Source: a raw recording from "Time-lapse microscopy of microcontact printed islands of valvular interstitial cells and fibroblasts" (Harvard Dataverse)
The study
A mechanobiology and biophysics project on collective cell behavior. Valvular interstitial cells and fibroblasts were grown as multicellular islands confined by microcontact printing and filmed over time.

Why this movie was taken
It is one of many island recordings in the deposit, and was not selected for what it shows; it may be uneventful. By the deposit's naming convention, "14-2" probably means sample 14, culture dish 2; no day in culture is given. "Hyperconfluent" is the depositor's word, presumably for very high cell density, but it is not explained. The file does not say which of the two cell types this is, and no treatment is stated. A single panel shows one roughly round island in phase contrast, without any label, so brightness is optical contrast and not a marker. There are 50 frames of 550 by 550 pixels; frame interval, total duration and pixel size are not recorded. The movie comes from a cropped GIF, converted to 8 bits with one contrast setting for the whole movie, so brightness can be compared between its frames but not with other movies.

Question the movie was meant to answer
How do cells confined in a printed island arrange themselves and move over time, individually and as a group?

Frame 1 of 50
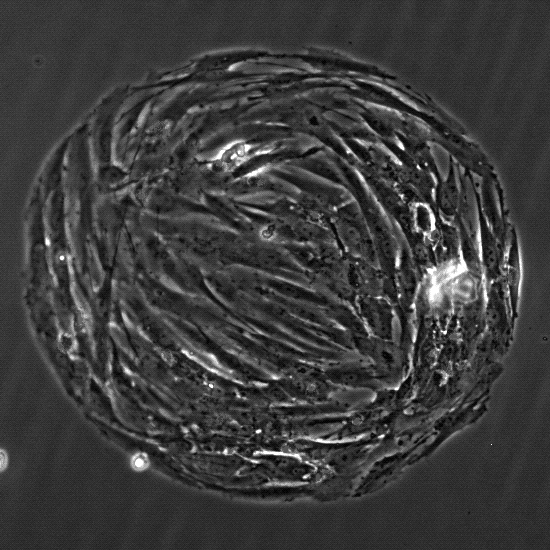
These are spindle-shaped mesenchymal cells, either valvular interstitial cells or fibroblasts, held on a round patch of printed adhesive protein. Such cells pull on the substrate and on their neighbours through actomyosin stress fibres and adhesions, and in other crowded cultures they line up side by side like rods in a nematic liquid crystal. A circular border normally turns the outer cells along the edge, and that order cannot fill a disc without mismatches (topological defects), typically two in the interior. The experiment asks how the cells arrange and move under this constraint.

The island is already packed and strongly ordered. Long, thin cells wrap the rim in several layers parallel to the border, while the core cells form a roughly straight, oblique array. This array meets the circling cells at steep angles at its left end and its lower right end, where orientation changes abruptly, as expected of defects. Near the right rim, a bright, out-of-focus mass probably marks cells heaped above the layer, possibly with dying cells or debris; phase contrast cannot separate these. Bright-edged seams and dark slits nearby suggest uneven contact or overlap between cells. Few cells are rounded, so most remain spread and adherent. A single frame cannot show whether the island rotates, flows or is jammed.

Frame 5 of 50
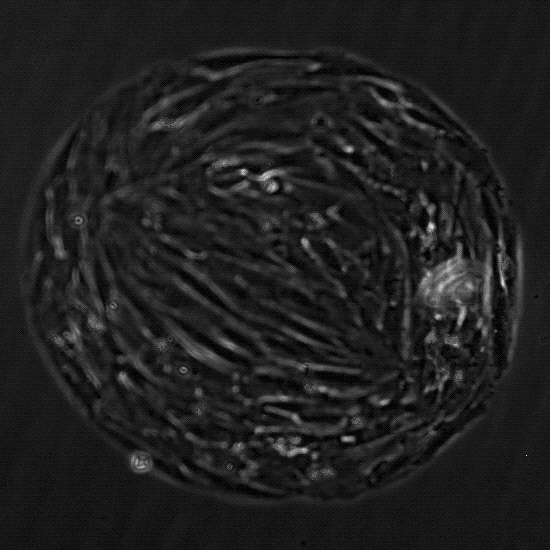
The island keeps its global order while individual cells rearrange within it. The core cells still run obliquely between the same two mismatch zones, where they fan into the circling rim layers, and the heaped mass stays in place. There is no clear whole-island rotation, so packing probably limits motion to local sliding and shape change.

Cells beside the mass close the bright-rimmed opening between them over the first few frames, and the dark slits in the right core give way to short, bright-edged processes. Protrusion or neighbours pulling together could do this.

At the upper right rim, one cell is compact, lumpy and very bright in frame 4, then is replaced in frame 5 by two lens-shaped bodies end to end along the border, joined at a narrow waist. This best fits mitotic rounding followed by two daughters spreading along the rim, although the rounded stage lasts a single frame. The general dimming and loss of fine detail look like illumination and focus drift, not thinning cells.

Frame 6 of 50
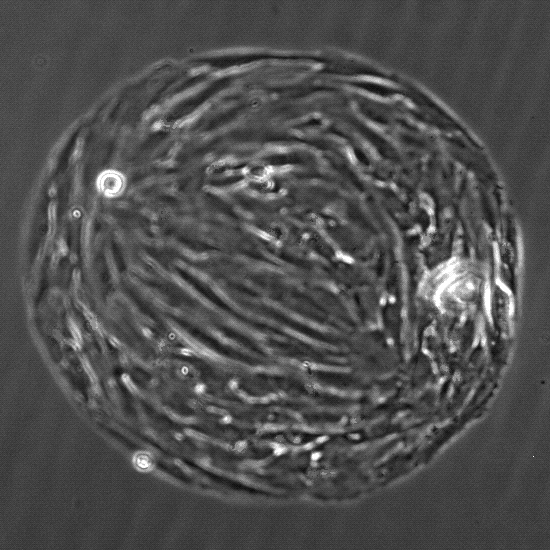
A rounded body appears at the left mismatch zone, where the core cells fan into the circling rim layers. Only faint, flattened profiles lay there one frame earlier. Its concentric rings suggest a compact sphere above the focal plane. A cell may have rounded up for division, with cortical actomyosin tension and loosened adhesions lifting it, or it may be dying and being squeezed out. A loose cell drifting in from the medium would look the same, so its next state matters: two daughters, respreading or departure. Extrusion is favoured at some orientation defects in other epithelia, but one coincidence here proves no such link.

The surrounding cells keep their alignment, and the heaped mass stays in place, so the disturbance is local. In the upper core, the cells around a small bright body shift their outlines slightly. The brighter cells do not indicate thickening: the cell-free background brightens too, supporting the earlier illumination explanation.

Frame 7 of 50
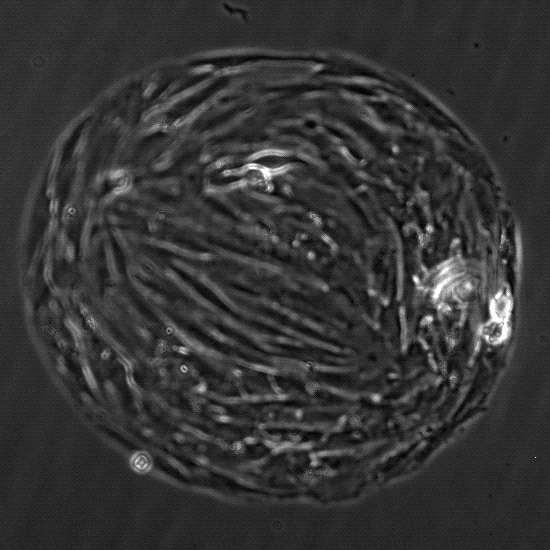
Two compact, highly refractile bodies now sit against the right rim, just outside the heaped mass, where one frame earlier there were only thin, bright-edged processes running along the border. Cells there have rounded up and lost much of their spread contact. A touching pair suggests a late division, with cortical tension still holding the daughters round. However, the lower body looks lumpy and granular, which could instead mean blebbing in a dying cell. Whether they respread or shrivel should decide.

At the left mismatch zone, the rounded body has given way to a dimmer, irregular ring-like profile level with its neighbours. Respreading after brief rounding fits, but no daughter pair is resolved, and a loose cell that left would also explain it.

In the upper core, cells beside the small bright body now show sharp, arched edges around a dark slit, probably because neighbours are pulling apart or lifting locally. The oblique core array and rim layers keep their order, so these changes remain local.

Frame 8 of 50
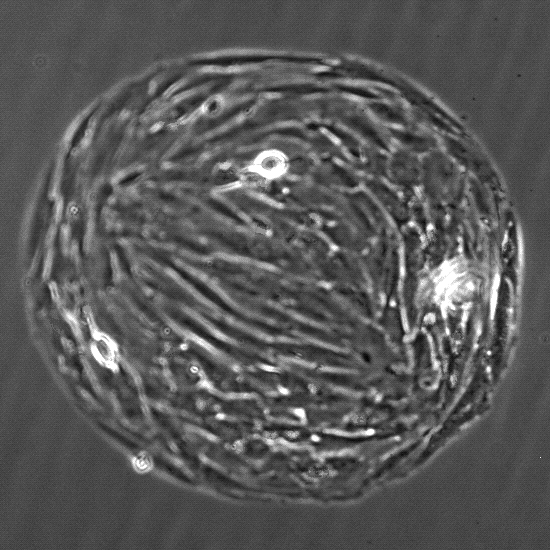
Cells keep rounding and flattening one at a time while the packed island holds its pattern. In the upper core, a cell has become a compact, bright-haloed body with a short tail, replacing the arched edges and dark slit. Those edges, which I read as neighbours pulling apart, may instead have been this cell starting to retract. Mitotic rounding is likely, with the tail a remaining attachment, though detachment before death looks similar. Near the lower left rim, another cell is thickened and bright-edged but still tapered along the border, so it is only partly rounded or beginning to respread.

The refractile pair at the right rim is gone, leaving slender bright profiles along the border with a few small granules. Daughters flattening into the rim alignment would fit, but the granules keep death or loss possible. The left mismatch zone no longer has its ring-like profile, again without a resolved daughter pair. The right-rim pair showed in a single frame and the left body in two, so rounding so far lasts about one or two frame intervals.

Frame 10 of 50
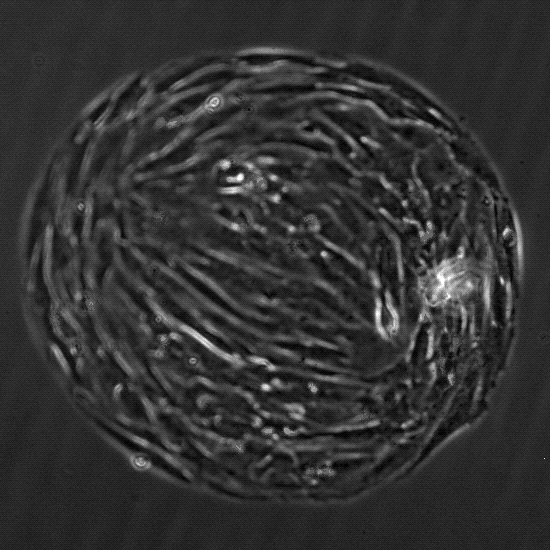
The rounded cells return to the layer by different routes. The partly rounded cell near the lower left rim becomes a long, thin profile in frame 9, made of two segments end to end along the border, and by frame 10 it blends into the rim cells. This favours a division whose daughters respread along their neighbours, though no touching round pair was caught.

The upper core cell stays rounded through frame 9, with irregular lobes along its tail, then gives way to short, bright pieces. Those pieces could be retraction ends of a respreading cell or blebs and remnants of a dying one; no daughter pair is clear.

At the lower right mismatch zone, the seam beside the heaped mass becomes a narrow wedge, then a thick-edged, oval hairpin that still tapers along its neighbours. This is probably a cell thickening and starting to round between converging neighbours, although a retracting cell end would look similar. The oblique core and rim layers persist, so these rearrangements remain local.

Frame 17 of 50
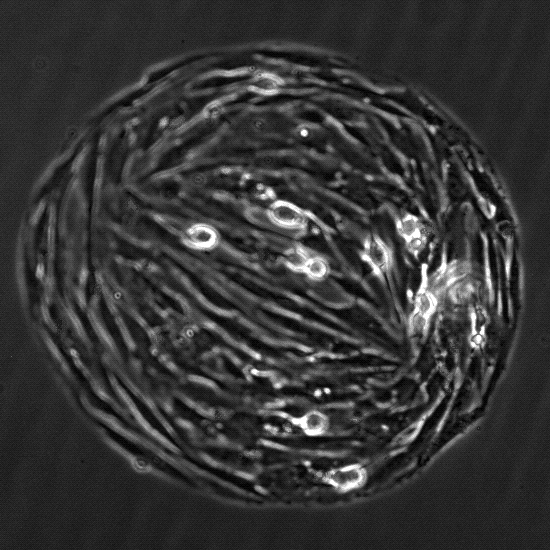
Many cells now appear to be dividing within the packed layer. At the lower right mismatch zone, the thick-edged cell becomes two touching round bodies in frame 11, which lengthen in frame 12 and by frame 13 lie as slender profiles along their neighbours. A top-rim cell gives a round pair aligned with the border, then flattens. At the lower right rim, a spindle-shaped swelling in frame 12 becomes a two-lobed body in frame 13 and is thin again by frame 14. In the lower left core, a cell stays rounded, with a tail, through frames 11 to 13, then forms a bright, multi-lobed cluster before lengthening, so the time spent round varies.

A pair also stands in the upper core in frame 11, where the earlier rounded cell had broken into pieces. Lumpy remnants persist, so division and death both remain possible.

By frame 17 roughly ten cells are rounded or refractile, mostly new, so packing has not obviously stopped proliferation. One beside the heaped mass is a sphere in frame 16 and a pair along the seam in frame 17.

The core cells converge more sharply at the lower right mismatch zone. Global order persists, so daughters seem to rejoin the existing alignment.

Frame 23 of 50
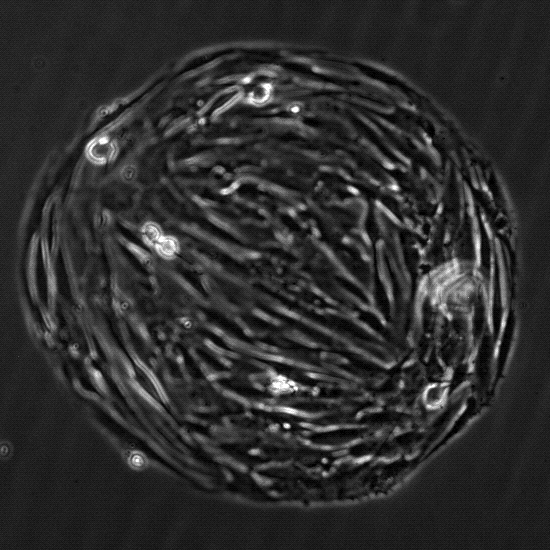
Cells keep dividing within the packed sheet, and the daughters rejoin its alignment. An upper core cell is a swollen oval in frame 19, a touching pair along the core axis in frame 20 and slender profiles by frame 21. In the right core, a pair stands along the fan in frame 18; one body flattens first, while the other stays round through frame 20. Another cell near the left mismatch zone goes from oval to pair over frames 22 to 23. A cell in the lower left core also becomes two-lobed in frame 19, but only small granules remain in frame 20, so it may have died. Spindles probably follow each cell's elongated shape, guided by remaining adhesions, as in other adherent cells [PMC7521479].

In the lower core, a cell that rounded in frame 18 becomes a granular clump in frame 20 and still has not respread by frame 23, so death is more likely there. Fewer cells are rounded now, about five, with new ones near the upper left and lower right rims. That may be chance.

The heaped mass persists. The left fan's tip shifts slightly inward, and the core cells drift a few degrees clockwise while the rim shows no net turn, so the island does not rotate as one body.

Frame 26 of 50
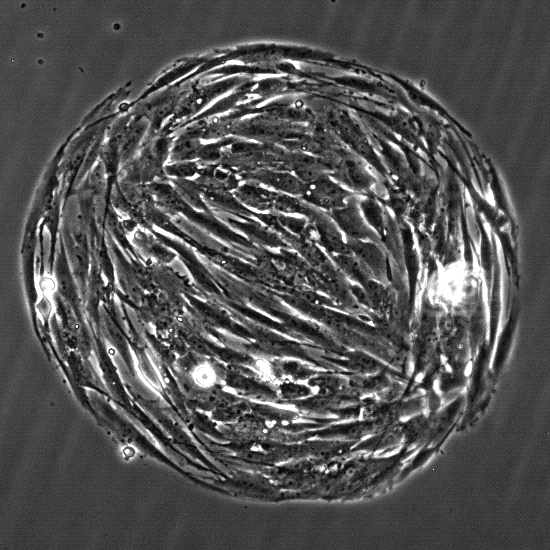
Cell division continues, and sister cells re-enter the layer at different speeds. Of the touching pair near the left mismatch zone, probably one daughter flattens along the core axis by frame 24, while the other stays round, turns lumpy in frame 25 and is flatter but irregular by frame 26. Lumpiness can therefore accompany respreading, when the cortex often blebs as adhesions rebuild, so I leaned too readily on granularity as a sign of death. The clump in the lower core still has not respread, so death remains likely there.

A cell beside that clump rounds in frame 24 and flattens over the next two frames, without resolved daughters. A left-rim cell rounds in frame 25 and becomes two bodies stacked along the border, probably dividing parallel to it. Another in the lower left core stays round.

Sharper focus in frame 26, not remodelling, reveals broad, flat core cells with bright edges, tapering together at the lower right mismatch zone. Global order persists without clear rotation.

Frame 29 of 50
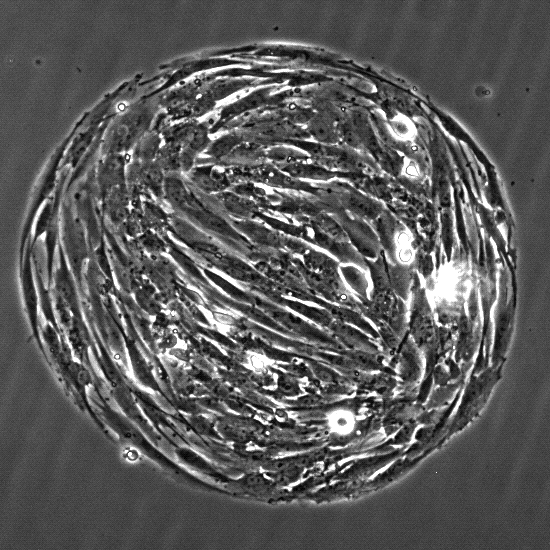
Cells continue to enter division one or a few at a time, without disturbing the island's overall order. Beside the heaped mass, a cell swells into an oval in frame 28 and becomes two touching bodies in frame 29, stacked along the steep seam where core meets rim. Its division axis therefore follows the local cell alignment, as in earlier pairs. The left-rim pair has flattened into the border by frame 27, while the long-rounded cell in the lower left core vanishes with no daughters resolved.

An oval cell in the lower left core has mostly flattened after one frame. By contrast, a new sphere in the lower core stays round through frames 28 and 29. Two refractile bodies appear in the upper right core in frame 29; their fate is open. The lower core clump still fails to respread, supporting death.

Both tips of the core array now seem slightly farther inward, and a cell curves around the lower right tip. Local turnover and sliding probably shift the mismatch zones gradually, without clear whole-island rotation.

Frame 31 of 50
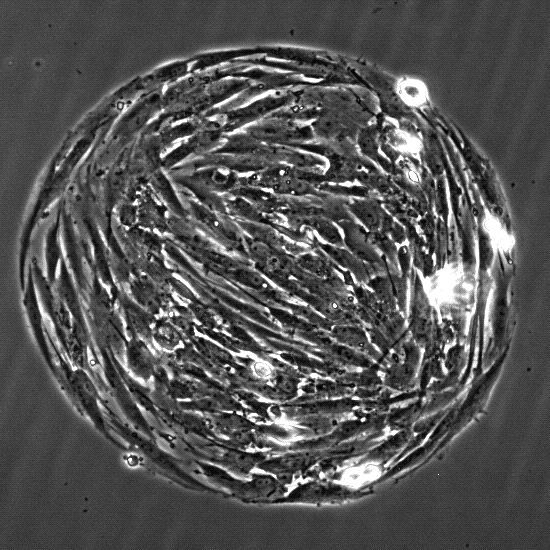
Several cells pass through division almost together, and most daughters settle into the local alignment. A bright-edged oval in the right core becomes two touching round bodies along the core axis in frame 30 and merges into the layer by frame 31, while the pair on the nearby seam has already flattened. At the lower right and right rims, ovals become two-lobed bodies along the border, suggesting that curved neighbours also guide spindle orientation.

The lower core offers an exception: a pair appears steeply across its neighbours in frame 30, then spreads along them by frame 31. It may be the earlier sphere, but that would have had to shift about two cell diameters in one frame, so a separate division is equally possible. Respreading, not only spindle orientation, can therefore restore alignment.

A round cell bulges from the upper right rim through both new frames, its fate unresolved. The two refractile bodies in the upper right core also stay bright, the upper one turning lumpy by frame 31. The lower core clump remains compact. The left fan now converges more sharply and slightly farther outward, so the inward shift I described was not a steady drift.

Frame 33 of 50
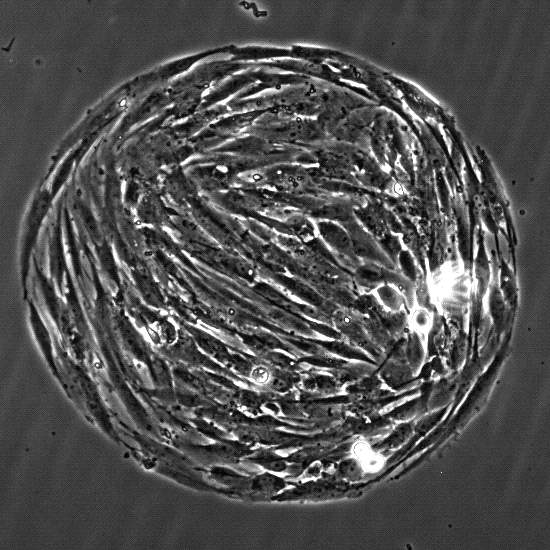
Divisions near the rim finish while another cell rounds up inside, so turnover stays asynchronous. The round cell at the upper right rim lengthens along the border in frame 32 and flattens by frame 33, without resolved daughters. The right-rim body has already merged with its neighbours by frame 32.

The lower right rim pair stays refractile but turns: two lobes lie along the border in frame 31, then steeply across it in frames 32 and 33. If it is the same pair, weakly attached daughters have probably pivoted, so its earlier alignment was not stable evidence for spindle guidance by neighbours. A second dividing cell replacing it is possible.

On the seam beside the heaped mass, a cell becomes a sphere in frame 33 with tails along the seam, probably mitotic rounding that keeps its end attachments. In the upper right core, the larger refractile body becomes irregular and flattens by frame 33, while the smaller stays compact, as a dying cell might. The ringed, granular sphere in the lower core still does not respread, consistent with a dead or dying cell.

The left fan's tip moves inward again, so this mismatch zone seems to fluctuate as cells slide, while global order holds.

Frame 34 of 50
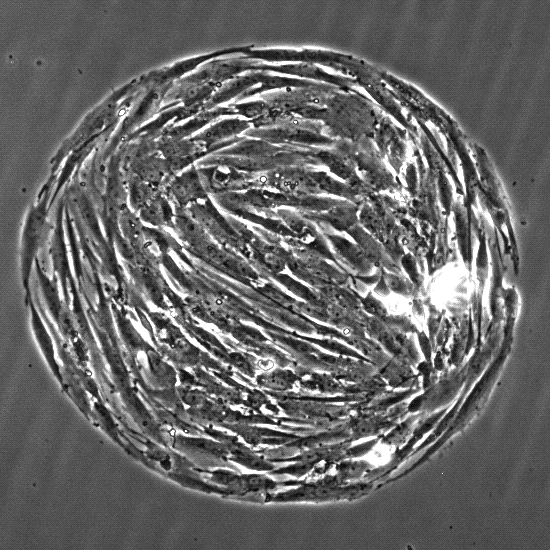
Cells at the seam and lower right rim change shape while the island keeps its overall order. The sphere beside the heaped mass gives way to narrow profiles along the seam, and next to it, toward the core, the bright-edged oval becomes a bright, irregular body. The sphere probably elongated as the oval began rounding, but the sphere could instead have shifted sideways. With no daughter pair resolved, its division remains unproven. Scalloped bright edges beside this body suggest that neighbours are being tugged or partly separated.

The lower right rim pair shrinks to one smaller, irregular bright patch, probably daughters flattening unevenly, although loss of one cell is possible. At the right rim, a small notch and outward bulge suggest that a border cell has retracted or been pushed outward.

The lower core sphere is now a heart-shaped outline, slightly displaced; a focus change may contribute, but it still does not respread, fitting a loosely attached dead or dying cell. The left fan stays nearly in place, without clear island rotation.

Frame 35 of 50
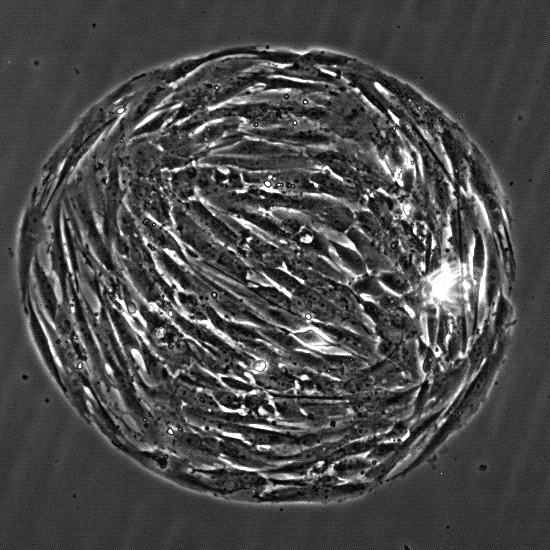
The cells beside the heaped mass spread back into the layer, so the disturbance there was brief. The bright, irregular body is gone, and flat, dark cells with short, bright slits between them occupy its place. The scalloped edges of its neighbours have relaxed into longer outlines, which supports temporary tugging by a rounded cell rather than lasting separation. Daughters may have flattened here, but no pair is resolved. The lower right rim pair has likewise given way to thin rim profiles and a short, bright edge, fitting completed respreading, though loss of a cell remains possible.

In the lower right core, a cell becomes a bright-edged diamond, still tapered along its neighbours. It is probably thickening as it begins to round, though local lifting would look similar.

The lower core sphere is round again, so its heart-shaped outline was temporary; it still does not respread. Core and rim order persist. The heaped mass looks smaller, but the whole image has dimmed, so this is not evidence of spreading.

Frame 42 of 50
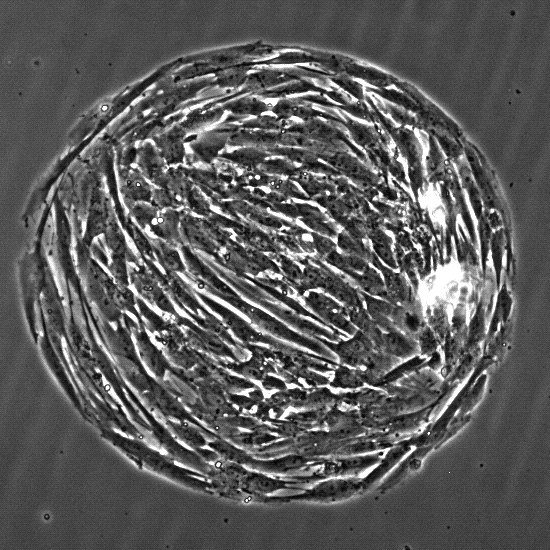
Division continues in the core, and one case shows that a cell need not round fully between frames to give a daughter pair. The diamond-shaped cell in the lower right core becomes two tapered bodies end to end along the core axis in frame 36, then merges into the layer by frame 37. In the right core, a cell is a sphere in frame 36 and a touching pair in frame 37; flatter, dark-bodied profiles lie there by frame 39. At the lower left rim, an oval in frame 38 becomes a pair in frame 39 and is gone by frame 40.

The non-spreading sphere in the lower core disappears after frame 36, fitting detachment or breakup of a dead cell.

The rim layers creep inward all round the island by about 0.4% of its radius per frame, while the outer border stays put. New rim cells or spreading must fill the edge, and contractile pull toward the centre could drive the flow.

At the lower right mismatch zone, broad, flat cells now lie between the core tips and the heaped mass, probably spreading as neighbours slide or retract. A second refractile patch appears just above the mass in frame 42, perhaps newly lifted or rounding cells. Global order persists without clear rotation.

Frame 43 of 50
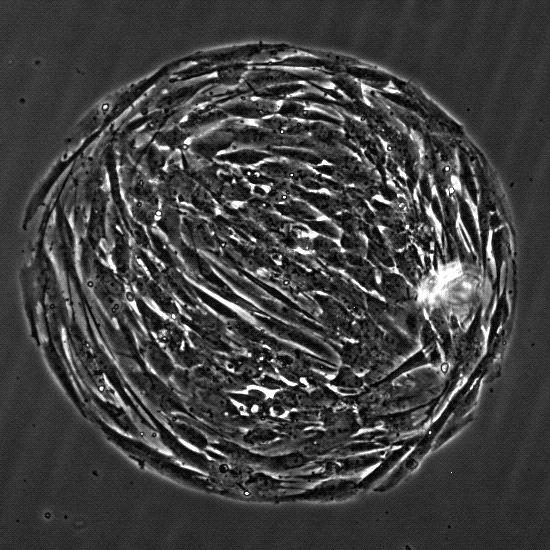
The cells above the heaped mass return to the flat layer within one frame, so the lifting there was brief. The second refractile patch gives way to slender, tapered profiles running steeply along the seam toward the mass. General dimming cannot explain this alone, because the mass beside it stays bright. Rounded cells or daughters probably respread along their neighbours, but no pair is resolved, and loss of loosely attached cells is possible. A small bright body and granule now lie a little nearer the upper rim, and could be a retracting cell end or a remnant.

At the lower right mismatch zone, the dark cell between the broad, flat ones becomes thinner and longer, with concave sides, as expected of a cell stretched between end attachments. In the mid-core, a compact bright body becomes an irregular, ringed patch, either respreading or blebbing.

The heaped mass keeps its place, and the core and rim order persists without clear rotation.

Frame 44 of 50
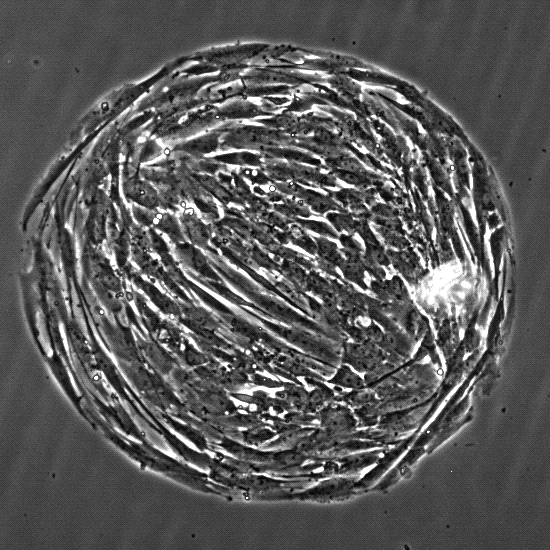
Cells in the upper core slide past their neighbours, so the packed sheet is shearing locally rather than turning as a whole. The junction where these cells converge near the upper left rim shifts by about 7% of the island radius, mostly along the border and only slightly outward, together with a small adherent body. A cell tip behind it shifts the same way by less. The long cells of the lower core move only about a third as far or less, and the left and lower borders barely move, which argues against image drift. Contractile pull along the rim or crawling along neighbours could drive this.

At the lower right mismatch zone, the concave cell thins further, supporting stretching between its end attachments. A bright edge now runs from the heaped mass toward the rim, perhaps a cell margin pulled taut or lifted.

In the lower right core, a lumpy, refractile body appears where flat cells lay, either rounding for division or dying. The mid-core ringed patch shrinks and dims despite overall brightening, which favours respreading, though loss of material is possible. The small bright body above the mass has gone, fitting a flattened cell end or a lost remnant.

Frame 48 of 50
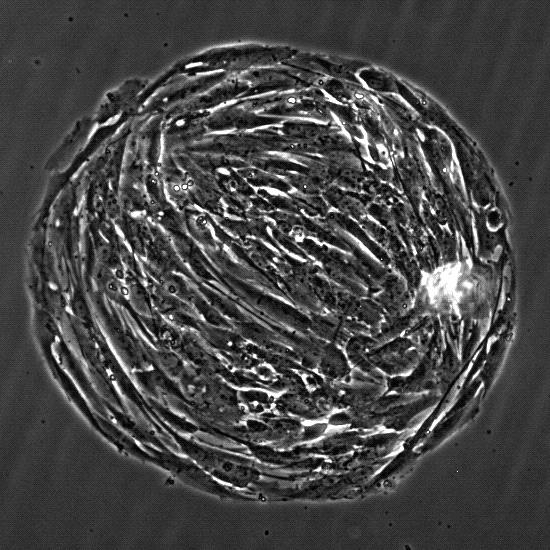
Division still works in the packed sheet. Near the top rim a cell rounds in frame 45, forms a touching pair roughly along the border in frame 46, and lies among slender profiles by frame 47. In the lower core, a flat cell draws up into a thick, bright-edged body in frame 47 and becomes two bodies joined end to end in frame 48, probably dividing without full rounding between frames. An upper core cell rounds in frame 45 too, but flattens to a lens-shaped profile one frame later with no daughters resolved. The lumpy body in the lower right core is gone by frame 45, its fate unknown.

The left fan's cells now end on a steep, continuous bright edge against the rim cells, so the convergence point has broadened into a seam, probably as cells slide and spread. At the lower right mismatch zone, the stretched cell is still a long dark bridge in frame 46 but only a faint, thin process by frame 48, and the mass's bright edge has gone. Partial retraction or flattening would fit.

A rounded, ring-like cell persists at the right rim in frames 47 and 48, while thin lobes extend at the upper left border. Global order holds without clear rotation.

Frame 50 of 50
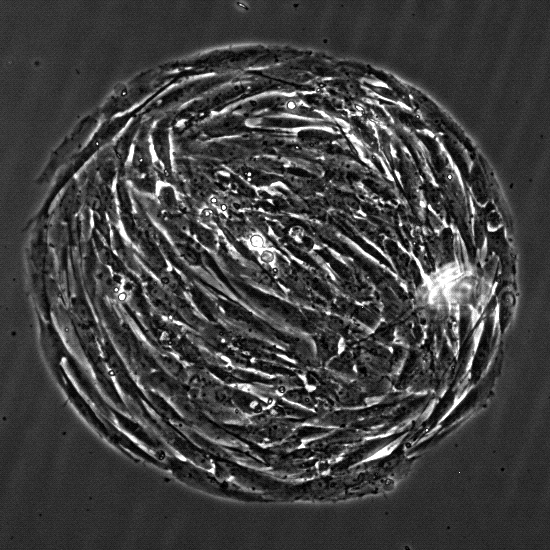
Cells keep rounding and flattening while the crowded island holds its pattern to the end of the recording. Near the upper right rim, a lumpy, refractile body appears in frame 49 and gives way to slender border-aligned profiles by frame 50, probably respreading, though loss of a loose cell is possible. In the mid-core, two unequal round bodies then appear along the core axis where flat cells lay; they could be new daughters or rounded cells above the layer, and their fate goes unrecorded.

The joined bodies in the lower core flatten into narrow profiles along their neighbours, completing a probable division. The left fan's seam breaks into several steep cell edges, so it too was temporary. A thin dark process still reaches toward the heaped mass.

Across the movie, the rim shows no net rotation beyond about 2 degrees, yet the cells are not jammed. The rim layers creep inward by roughly a sixth of the island radius inside a fixed border, and the core cells swing several degrees clockwise. The left mismatch zone ends nearly 30 degrees clockwise of where it began, near the upper left rim, while the lower right zone mostly holds its place. The confined order therefore tolerates steady turnover and slow flow.

